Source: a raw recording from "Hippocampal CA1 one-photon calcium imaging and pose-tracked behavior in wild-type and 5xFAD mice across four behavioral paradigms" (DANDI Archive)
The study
A collection of one-photon miniscope recordings from dorsal hippocampal CA1 of freely moving wild-type and 5xFAD mice in open-field and contextual fear tasks, made for asking how CA1 cells represent place, movement, objects and context across days, genotypes and treatments.

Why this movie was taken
One recording of many, not chosen for its content. Wild-type female H27, 8 months old, explores a 44 x 44 cm arena with four fixed objects, day 2 of 4. Virally expressed GCaMP6s brightens as calcium rises in active neurons, seen through a GRIN lens. Left: fluorescence, fixed contrast. Right: local dF/F above each pixel's 30th percentile, diffuse background subtracted, black 0 to white +19.7%; field-wide changes show only on the left. The 59.43 s clip starts 226 s into the session; each frame averages 10 raw frames (about 0.34 s). Pixel 2.53 µm. Rigid motion correction (up to 0.8 px), no bleaching correction; lossy compression leaves blocky texture. Scored: motionless 10.8-11.9 s; rearing 7.7-8.7, 25.8-26.5, 37.5-38.9, 42.8-45.6, 55.6-56.9 s; centre 16.5-18.8, 38.1-41.3, 57.3-58.2 s; corner mainly 0-15.1 and 19.3-34.0 s; fastest about 46-50 s (5-9 cm/s). No object visit listed. The animal is not shown.

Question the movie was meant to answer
Where and when does local fluorescence change, and does it bear any relation to the scored behaviour or position?

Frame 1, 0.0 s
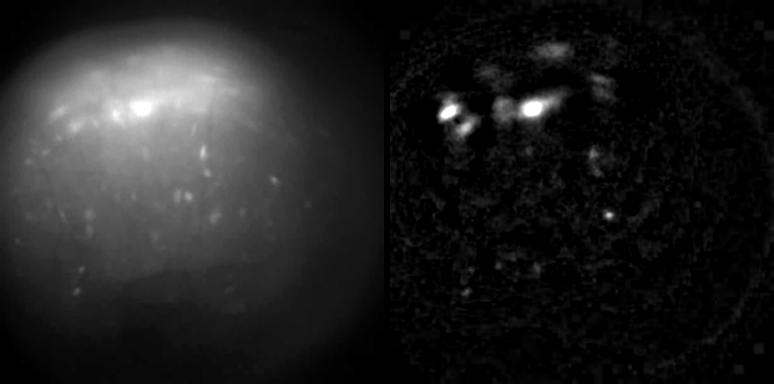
The system is dorsal CA1, the hippocampal output field whose pyramidal cells sit in a packed layer and integrate CA3 and entorhinal input under inhibitory control. In other work, many of these cells fire in bursts within particular places, so only a small subset is active at any moment. Spikes admit calcium, which GCaMP6s binds and reports as a fast rise and a decay lasting a second or more; the signal therefore outlasts the firing. The recording asks whether such events follow this wild-type mouse's position, rearing or speed.

The mouse is scored in a corner, and a few sources are already active. Two strong calcium signals and a weaker neighbour lie along the brightly labelled band, while one compact, soma-sized source is active well away from it. The larger signal has a tapering flank and is wider than one soma, so it probably blends neighbouring cells or scattered light; the faint broad patches are probably out-of-focus activity. Many other spots are bright in raw fluorescence but nearly absent in dF/F, so they are near their own baseline: brightness there reflects indicator level or resting calcium, not current firing. These events began before the clip or at its start, so their onset, and any link to the corner, cannot be judged yet.

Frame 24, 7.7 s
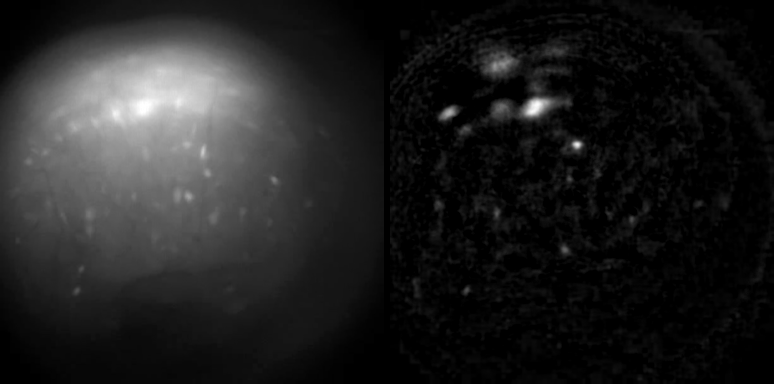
CA1 activity passes between a few cells while the mouse stays mainly in the corner, on top of a slower decline in the band. The compact cell away from the band fades by 1.3 s, brightens again from about 2.7 s to a peak near 4.0 s and is gone by 6.4 s. It therefore probably fired two separate bursts, each followed by calcium clearance and GCaMP6s unbinding. A different compact cell near the band switches on between 5.4 and 6.0 s and is still bright at 7.7 s. Its onset precedes the scored rear, so rearing itself did not start it, though preparatory movement could have.

The band sources weaken over several seconds, slower than a single GCaMP6s transient usually decays. Repeated firing or slowly falling calcium could explain this; bleaching may contribute, but their unequal fading argues against it alone. A diffuse patch beyond the band starts to rise about 6.4 s, more than a second before the rear, and peaks as the rear begins. It is probably out-of-focus activity; rearing cannot have started it, and one coincidence cannot establish a link with preparation for it.

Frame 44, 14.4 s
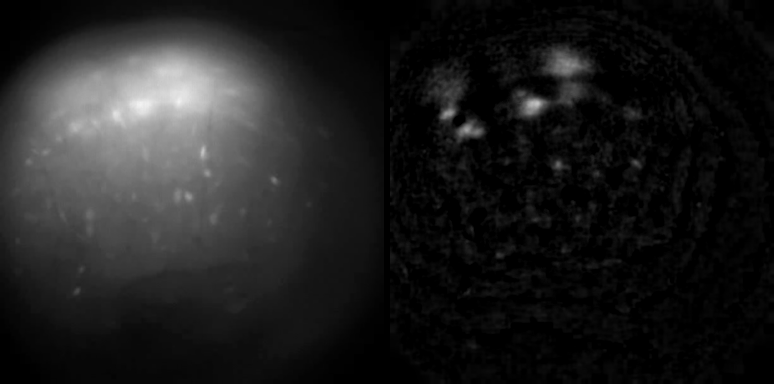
A new CA1 source switches on in the band just as the mouse's brief stillness ends, while older signals wane. It is faint by 11.4 s, clear by 11.8 s and at its peak by 12.1 s, so its firing probably began in the last half second of stillness, before movement resumed at 11.9 s, though that margin is close to one sampled image. Its peak then dims. At 13.1-13.4 s the weaker neighbour seen at the start of the clip, which had almost faded, lights up again beside it, giving two lobes that persist at 14.4 s. These are probably neighbouring cells with staggered activity. In other work, CA1 cells can fire in sharp-wave ripples during immobility, but calcium imaging this slow cannot identify one.

The compact cell seen before the rear halves by 8.7 s and then fades slowly, as expected after a short burst. The main band source dims only gradually through rearing and stillness, so its elevated calcium does not depend on ongoing locomotion. The diffuse patch that peaked at the rear outlasts it and fades from about 10 s, while its neighbour strengthens through 14.4 s. That opposite course makes shared tissue movement or a field-wide shift less likely and suggests separate out-of-focus activity.

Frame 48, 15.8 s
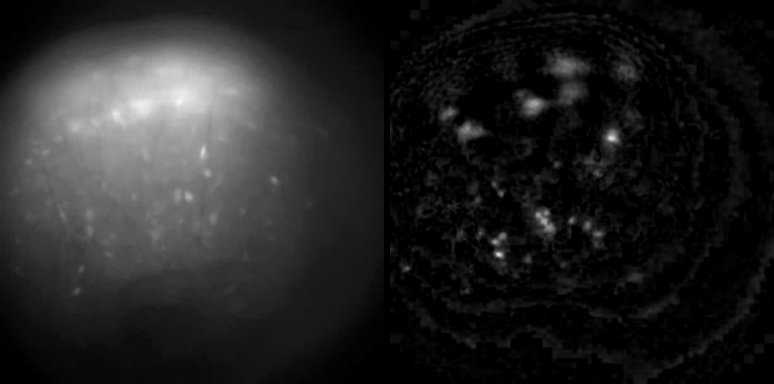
CA1 shifts from a few isolated sources to clustered recruitment away from the band, around the scored end of the corner stay at 15.1 s. One compact source switches on by 14.8 s with a faint second one at a distance. Close neighbours join the first at 15.1 and 15.4 s, and by 15.8 s a tight group of spots lights up between the two sites. A larger source nearer the band rises separately from 15.4 s.

Raw fluorescence rises with them by about 15-25% across the area away from the band, but only about 2% in the band, from 14.8 s to a plateau near 16 s. The established band sources barely change, so this is not a uniform brightening. Fixed landmarks in the tissue neither move nor sharpen. The lift therefore probably comes from neuropil and out-of-focus cells, although changing blood absorption as the mouse starts to move could contribute.

Shared input around departure could recruit these cells, but the first onset precedes the scored exit and one coincidence proves nothing. The local, stepwise joining also fits a spreading calcium event, in neurons or possibly glia. However, calcium microwaves reported in CA1 after viral indicator expression advance at only 5-25 µm/s (PMC11265795), slower than this joining over more than 100 µm in a second, and the separate starting sites argue against a single simple front.

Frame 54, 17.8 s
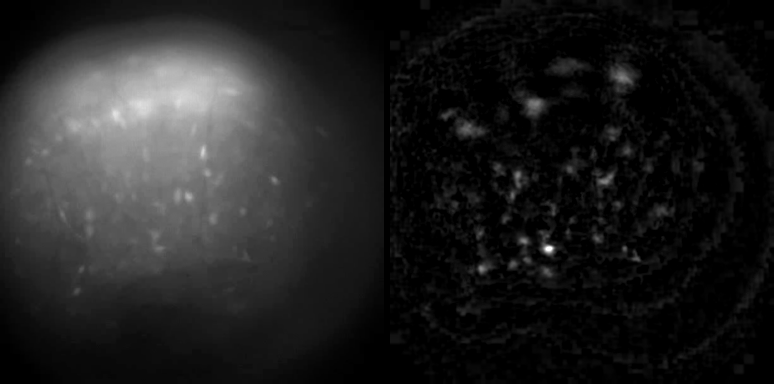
CA1 activity turns over as the mouse enters the centre: the cluster recruited around the corner exit dies away and a different compact cell takes over. The tight group of spots fades by 16.5 s, within about a second, while a source beside the first cluster appears at 16.1 s and is weaker by 17.1 s. The larger source near the band peaks around 16.1 s and declines more slowly.

A compact source then switches on between 17.1 and 17.5 s and is the brightest at 17.8 s, probably one cell bursting. Its onset follows centre entry at 16.5 s, so it could be a place or movement response, but a single crossing cannot show that.

The scattered, staggered onsets give no clear advancing front, which weakens the spreading-wave reading without excluding it. The diffuse lift of the previous seconds only partly subsides, and an angular structure begins to brighten slowly. The tissue shows no measurable displacement, so movement does not readily explain these changes, though the faintest spots cannot be assigned to cells. The outermost diffuse patch strengthens until about 17.5 s while its neighbour fades, supporting separate out-of-focus sources.

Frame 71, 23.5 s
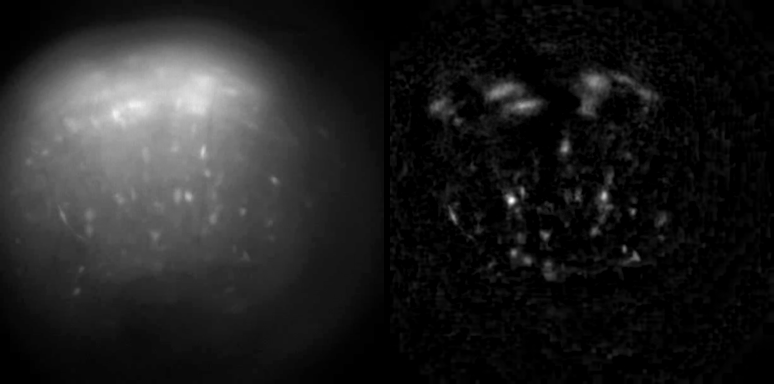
CA1 activity moves back toward the band as the mouse leaves the centre and returns to the corner. The compact cell that lit up in the centre stays near its peak until 19.5 s, falls to about half by 20.8 s and is gone only near 21.8 s. That slow fade fits calcium clearance after firing that ended around the centre exit, and it also fits a place response, so this one visit cannot separate them.

A second compact source starts to rise at 18.8 s, as the centre visit ends, and is at its peak by 19.1 s. Other spots away from the band light up one after another between 18.1 and 20.5 s, and most fade within two to three seconds, so many are probably separately active cells. An angular structure brightens gradually to a peak near 20.5 s, and a thin curved process joins from about 19.5 s and stays bright. Fixed landmarks do not sharpen at the same time, so a field-wide focus shift is unlikely. Slow calcium in dendrites or glia is plausible, because the CAG promoter used here is not restricted to neurons (PMC8426581).

The band source strengthens to about 21 s, then a neighbour rises beside it. By 23.5 s the outer band signal has broadened, with matching raw brightening, probably from several blurred cells or neuropil. Two compact sources away from it, one firing twice (21.8 and 23.5 s) and one newly evident near the band at 22.8 s, suggest separate later bursts during the corner stay.

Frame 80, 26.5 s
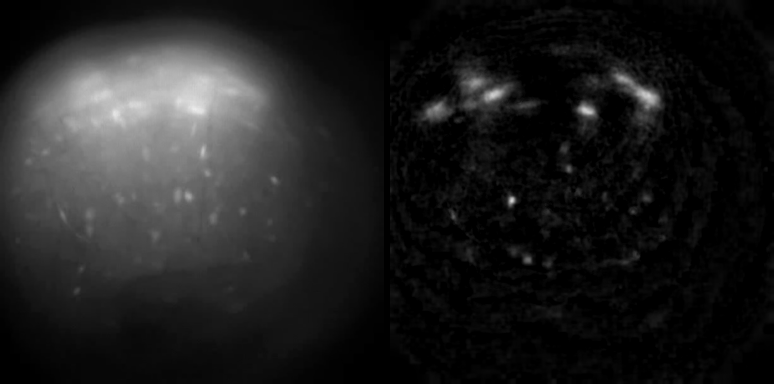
CA1 activity becomes concentrated along the band while the mouse stays in the corner, with a further rise as it rears. One compact source, probably a cell, switches on between 23.5 and 24.2 s beneath the broad blurred signal and remains bright through 26.5 s, outlasting that signal as it fades. Its onset well before the 25.8 s rear rules out rearing as its trigger, and its persistence suggests repeated firing or slow calcium clearance. Another established band source peaks around 24.5-24.8 s as its neighbour weakens.

Many small spots away from the band fade by 25.5 s while the diffuse raw signal there also subsides and fixed landmarks stay equally sharp. That fits a general fall in activity while the mouse stays nearly still. One compact cell dims with them but alone recovers strongly by 26.2 s, so it probably burst again.

Between 25.5 and 26.2 s, spanning rear onset, an elongated outer signal strengthens and a diffuse patch appears at the band's other end; both intensify by 26.5 s, with raw brightening. Out-of-focus cells or neuropil are probably recruited. The tissue shows no measurable sideways shift, although a small change in depth during the rear cannot be excluded.

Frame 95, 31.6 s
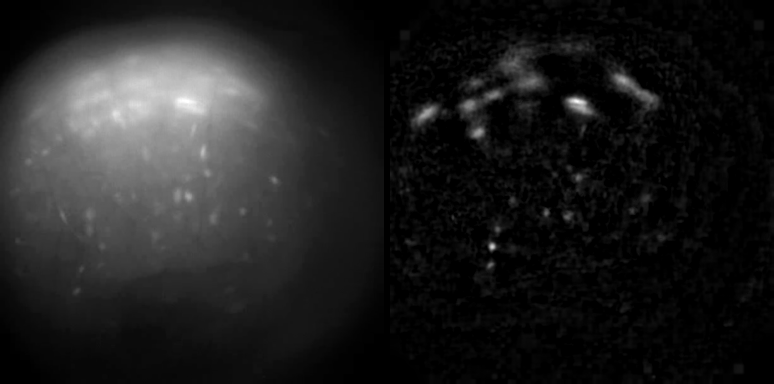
CA1 activity keeps changing hands while the mouse remains in the corner with no newly scored behaviour, so a coarse position label cannot account for these onsets; unscored small movements or internally generated firing could.

In the band, the source active since about 24 s dims until 28.2 s, then a closely apposed lobe rises by 28.9 s and dominates from 29.2 s, with matching raw brightening. This is probably a neighbouring cell joining, though renewed firing of one blurred group is possible. A faint thin streak below it may be a dendrite.

Away from the band, the cell that recovered during the rear peaks once more near 28 s and fades alongside a neighbour that had joined by 27.5 s. Another compact cell switches on between 28.5 and 28.9 s, then declines slowly.

The two signals that strengthened around the rear outlast it by seconds and fade gradually, favouring activity over a brief rearing-linked tissue shift. Late on, a diffuse patch grows beyond the band, and the source beside the band that first fired as stillness ended near 11.8 s lights up again by 31.6 s, this time with the mouse nearly still in the corner.

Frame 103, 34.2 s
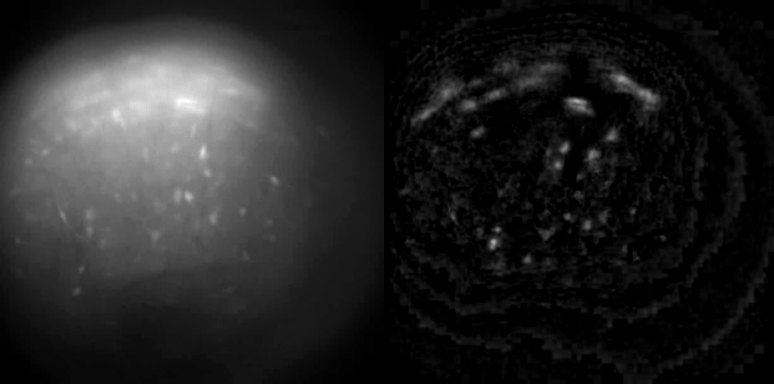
CA1 activity spreads again from the band into the area away from it, around the scored end of the corner stay at 34.0 s. A compact source, probably one bursting cell, switches on between 32.2 and 32.6 s below the main band source, then dims slowly. It is the same site that fired at 22.8 s, also during the corner stay. A close neighbour joins by 33.6 s, and two more sources appear nearby by 34.2 s. The first onset precedes the exit by more than a second, so leaving did not trigger it.

The source beside the band peaks at 31.9 s and fades, as after a brief burst, while the main band source persists.

Raw fluorescence climbs from about 32.2 s and by 34.2 s is some 13-20% higher away from the band, against about 4% within it, repeating the lift around the first corner exit. Fixed landmarks do not sharpen, so a focus shift does not readily explain it. Added neuropil and out-of-focus activity as the mouse prepares to move off is likely, or changing blood absorption. The outer band signal also lengthens, many faint spots emerge and the angular structure reappears weakly. Two similar lifts around corner exits strengthen the hint of a link with departure or movement, though both begin before the scored exit.

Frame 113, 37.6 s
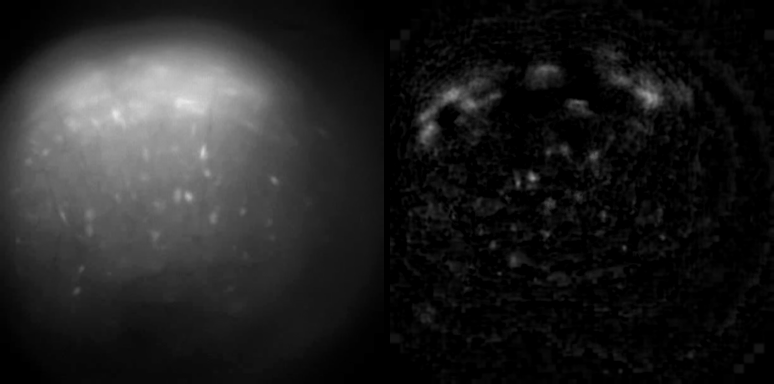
CA1 activity away from the band subsides after the corner exit, then shifts back toward the band before the next rear. Most of the scattered spots, the angular structure and the broad raw lift fade by about 35.9-36.6 s. The fading spots had switched on at different times, and fixed landmarks keep their sharpness, so ending bursts and falling neuropil signal explain this better than a change of focus. The lift around the exit was therefore transient, even though the mouse stays by the wall.

Against this quieter background, one compact source, probably a single bursting cell, switches on between 35.9 and 36.3 s. It has lost nearly half its signal by 37.6 s, with a faint neighbour beside it. Its onset falls outside the scored corner, centre and rearing periods.

Along the band, one end intensifies by 36.6-36.9 s, and a blurred outer signal gives way to a distinct rounded patch, probably out-of-focus cells, while the main source slowly dims. At 37.6 s, just after rear onset at 37.5 s, a new lobe extends the strengthened end and the opposite end broadens. Both ends also changed around the 25.8 s rear, but here the strengthening begins earlier, so preparatory movement or rear-related tissue shift are both possible.

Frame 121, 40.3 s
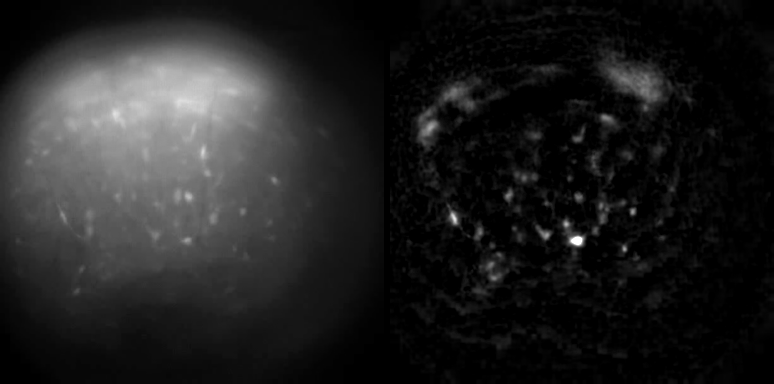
One CA1 cell away from the band fires strongly as the mouse rears and enters the centre. The compact source begins to brighten at about 38.3 s and is intense by 38.6 s, briefly showing thin extensions, probably dendrites filling with calcium, which favours a neuron. In raw fluorescence it rises about 85% above its earlier level by 38.9 s, the largest compact event so far. By 40.3 s it has lost just over a quarter of that rise, a decay that fits GCaMP6s and calcium clearance after one intense burst, with or without some continued firing. The onset comes about 0.8 s into the rear and close to centre entry at 38.1 s, so neither can be credited with it.

A weaker cell switches on around 37.9-38.3 s, at the site that fired first near the 15.1 s corner exit, and others follow by 38.9 s before fading, so recruitment is staggered. From 39.3 s a thin curved process brightens in a step, finished by 40.3 s, while the angular structure rises only slightly. Their different timing and the unchanged sharpness of fixed landmarks argue against one shared focus shift; slow calcium in a dendrite or glial process is possible. Along the band, the rounded patch and main source fade while the outer end broadens beyond the rear, which favours sustained out-of-focus activity over a rear-only tissue shift.

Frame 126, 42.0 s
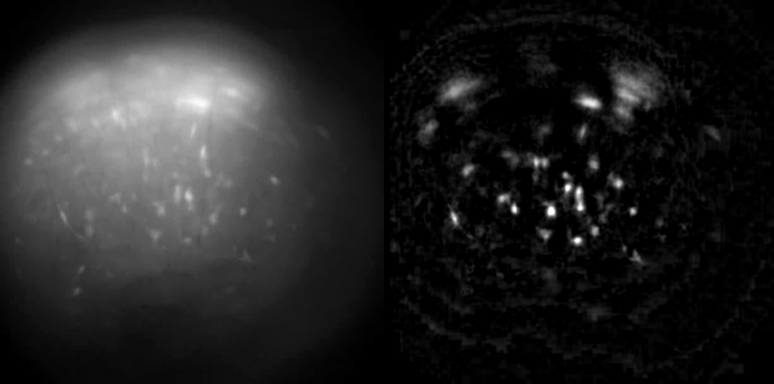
CA1 recruits a broad group of cells away from the band as the mouse leaves the centre, scored at 41.3 s. A tight pair of sources starts to rise by 41.0 s, others join by 41.6 s, and seven or more compact sources, spread over at least 100 µm, are bright together at 42.0 s. The curved process changes little and fixed landmarks stay equally sharp, so many of these sources are probably active cells; the angular structure brightens moderately with them. Shared excitatory input is favoured by so many cells lighting within one third of a second; a spreading calcium event could also produce staged joining, but the scattered onsets show no clear front yet. Recruitment starts just before the scored centre exit and precedes the 42.8 s rear. It resembles the cluster around 15 s, when the mouse also moved to the wall, though from a corner, so neither corner nor centre exit alone explains it.

Earlier, a cell beside the strongly active soma switches on by 40.6 s and fades after 41.3 s, probably a brief burst, while that soma slowly dims. Along the band, an elongated source rises from 41.6 s with matching raw brightening, and blurred signals at both ends strengthen. Raw fluorescence rises by about 10% across band and surround alike, suggesting wider recruitment, including neuropil, or a change in blood absorption.

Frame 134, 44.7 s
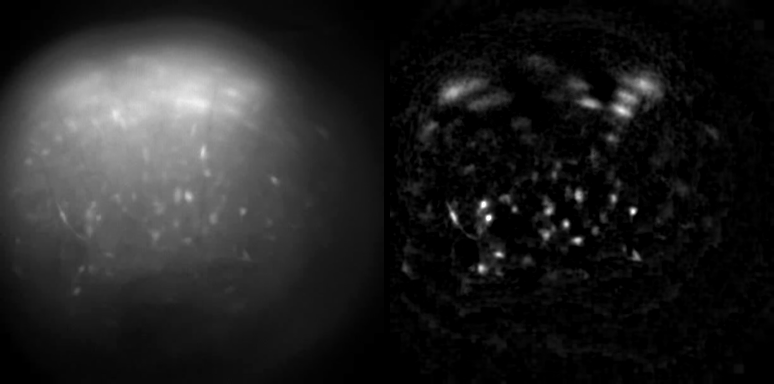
CA1 activity away from the band now moves in a rough outward sequence. The tight pair nearest the band fades between 42.3 and 43.0 s, while a compact source farther out is already strong by 42.6 s. Sources still farther from the band appear by 43.3 s, and a flanking pair and another distant spot light up by 44.0-44.3 s as many middle sources dim. Across the 20 or so onsets from 41.3 to 44.3 s, later ones do tend to lie farther out, over almost 300 µm in about 3 s. The order is loose, however: one distant cell had already fired on its own near 38.3 s, many cells lit together at 42.0 s, and the flanking pair is not the farthest group. The implied speed, roughly 50-170 µm/s, is well above the 5-25 µm/s of the calcium microwaves reported in CA1 after viral indicator expression (PMC11265795). Patchy sequential firing under shared input is therefore the more likely reading, with a faster spreading event not excluded.

The angular structure brightens to a peak at 42.6 s and then fades while the thin process stays steady, so these do not share one focus change.

The sequence began before the 42.8 s rear, so rearing did not initiate it. Along the band, a blurred patch resolves into stacked lobes from 42.3 s, a neighbour joins the dimming elongated source by 43.0 s, and another lobe appears at the opposite end by 44.3 s. Separate cell groups are probably being recruited, though rear-related tissue shift could shape the later lobes.

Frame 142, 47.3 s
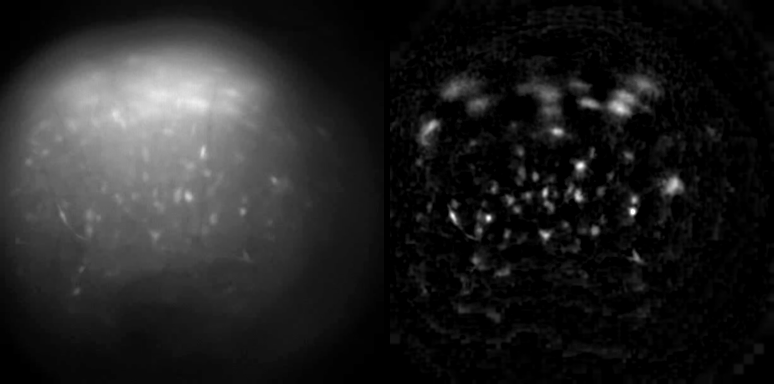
CA1 recruitment swings back toward the band and out to the field's flanks as the rear ends at 45.6 s and the mouse begins its fastest movement. The farthest sources and one member of the flanking pair fade between 45.0 and 46.0 s, while its partner dips and then fires again by 46.3 s, so the outward sequence goes no farther; this fits the end of separate bursts or a dying calcium event.

A source just below the band switches on by 45.3 s, while the mouse is still rearing. By 46.0 s the middle cell that fired repeatedly between 21.8 and 28 s in the corner is bright again, now by the wall, so it is not confined to the corner. A compact cell between the band and the middle group follows at 46.3 s, along with a larger, irregular flank source that also brightens in raw fluorescence, probably a cell with its processes or several cells. Another flank source strengthens by 47.0 s. The later, widely separated onsets could reflect running-related drive, although the first two precede or coincide with the start of acceleration.

A diffuse column grows mid-band as the stacked lobes persist. The angular structure dims and partly recovers while the thin process stays bright. Fixed landmarks do not sharpen, so a focus shift does not readily account for the faint spots.

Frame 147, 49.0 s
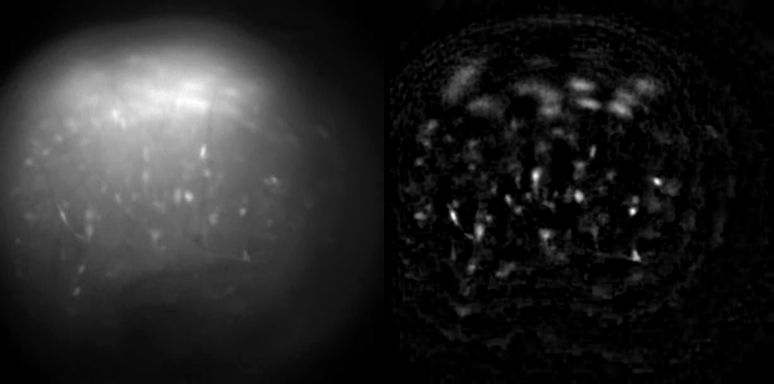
Active CA1 cells turn over while the mouse is still in its fastest stretch, so running speed alone does not set which cells fire. The compact cell between the band and the middle group dims from 48.0 s and has lost more than half its signal by 49.0 s, and the source just below the band and the large flank source also fade, consistent with bursts ending. A different cell on the other side of the middle group, at the site that fired alone near 36.3 s, strengthens from 47.3 s and is bright by 48.0 s. It then gains a short tail, possibly a dendrite or a neighbour below it. A compact source appears beside the fading flank signal by 49.0 s. These staggered replacements would fit place-tuned firing along a path, but the animal's track is not given, only that it stays by the wall.

Many faint middle spots weaken while the thin process stays bright and an angular structure strengthens, gaining a fine line. Fixed landmarks keep their sharpness, so these are probably separate activity changes rather than one focus shift. Along the band, one lobe brightens by 48.7-49.0 s and an outer patch elongates as the stacked lobes dim, suggesting separate blurred cell groups, though running-related tissue movement could contribute.

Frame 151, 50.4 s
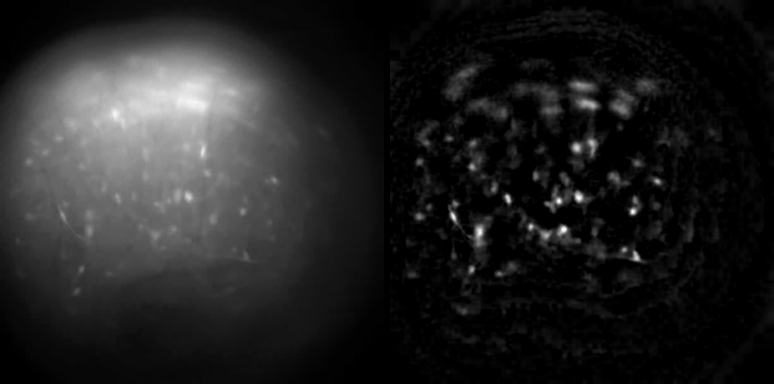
CA1 recruits a new set of cells away from the band as the fastest stretch, scored to about 50 s, comes to an end. A source beside a persistently active middle cell starts to rise at 49.4 s and is strong by 49.7 s. By then a round source has appeared nearer the band and its elongated neighbour has brightened. Two compact sources farther out switch on by 50.0 s, on either side of an established one, and the stronger keeps its brightness at 50.4 s. The first onsets precede the end of fast movement, so slowing is unlikely to have triggered them.

The staggered local joining resembles the recruitment around 42 s, but sources rise on both sides of the first one, so there is no simple outward front. Clustered firing under shared input is at least as likely as a spreading calcium event.

Meanwhile the tailed cell and the late flank source dim, probably as their bursts end. The thin process and angular structure change little, so a focus shift does not readily explain these onsets. The stacked band lobes weaken, while the elongated source that lit near 42 s and the lobe above it persist.

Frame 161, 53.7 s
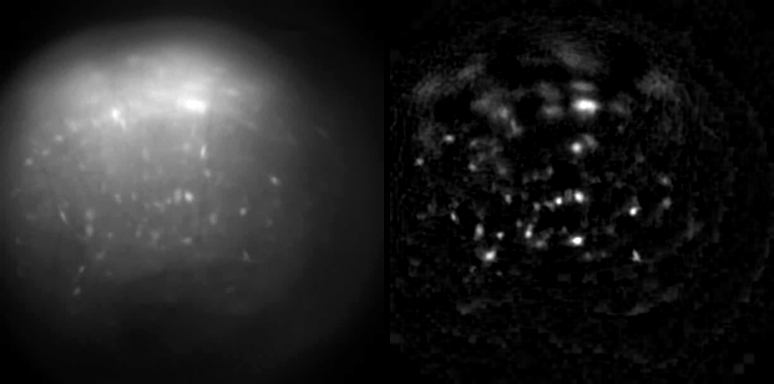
CA1 recruits cells one after another away from the band, although no rear, centre visit or corner stay is scored here, so none of those labels explains the sequence. The pair that lit up farther out around 50 s shows its stronger member peak near 51 s and dim after 51.4 s. Meanwhile a compact cell switches on at the end of the middle row at 51.0-51.4 s, and two sources farther out along the same line light up together at 52.0 s. All three decay over the next one to two seconds, probably as brief bursts end. By 53.7 s another cell beside the faded pair, the cell that burst so strongly at 38.3 s and one at the flank are bright, away from that line. The short ordered step could be a local calcium spread, but the simultaneous pair and the later scattered onsets fit patchy firing better.

Along the band, the elongated source that has been active since about 42 s brightens until about 52 s and stays high, with matching raw brightening, while its flanking signals fade. This favours sustained activity in one blurred group. The thin process and the angular structure weaken gradually over about two seconds along with many faint spots. Fixed landmarks do not blur, so falling calcium is a better explanation than lost focus.

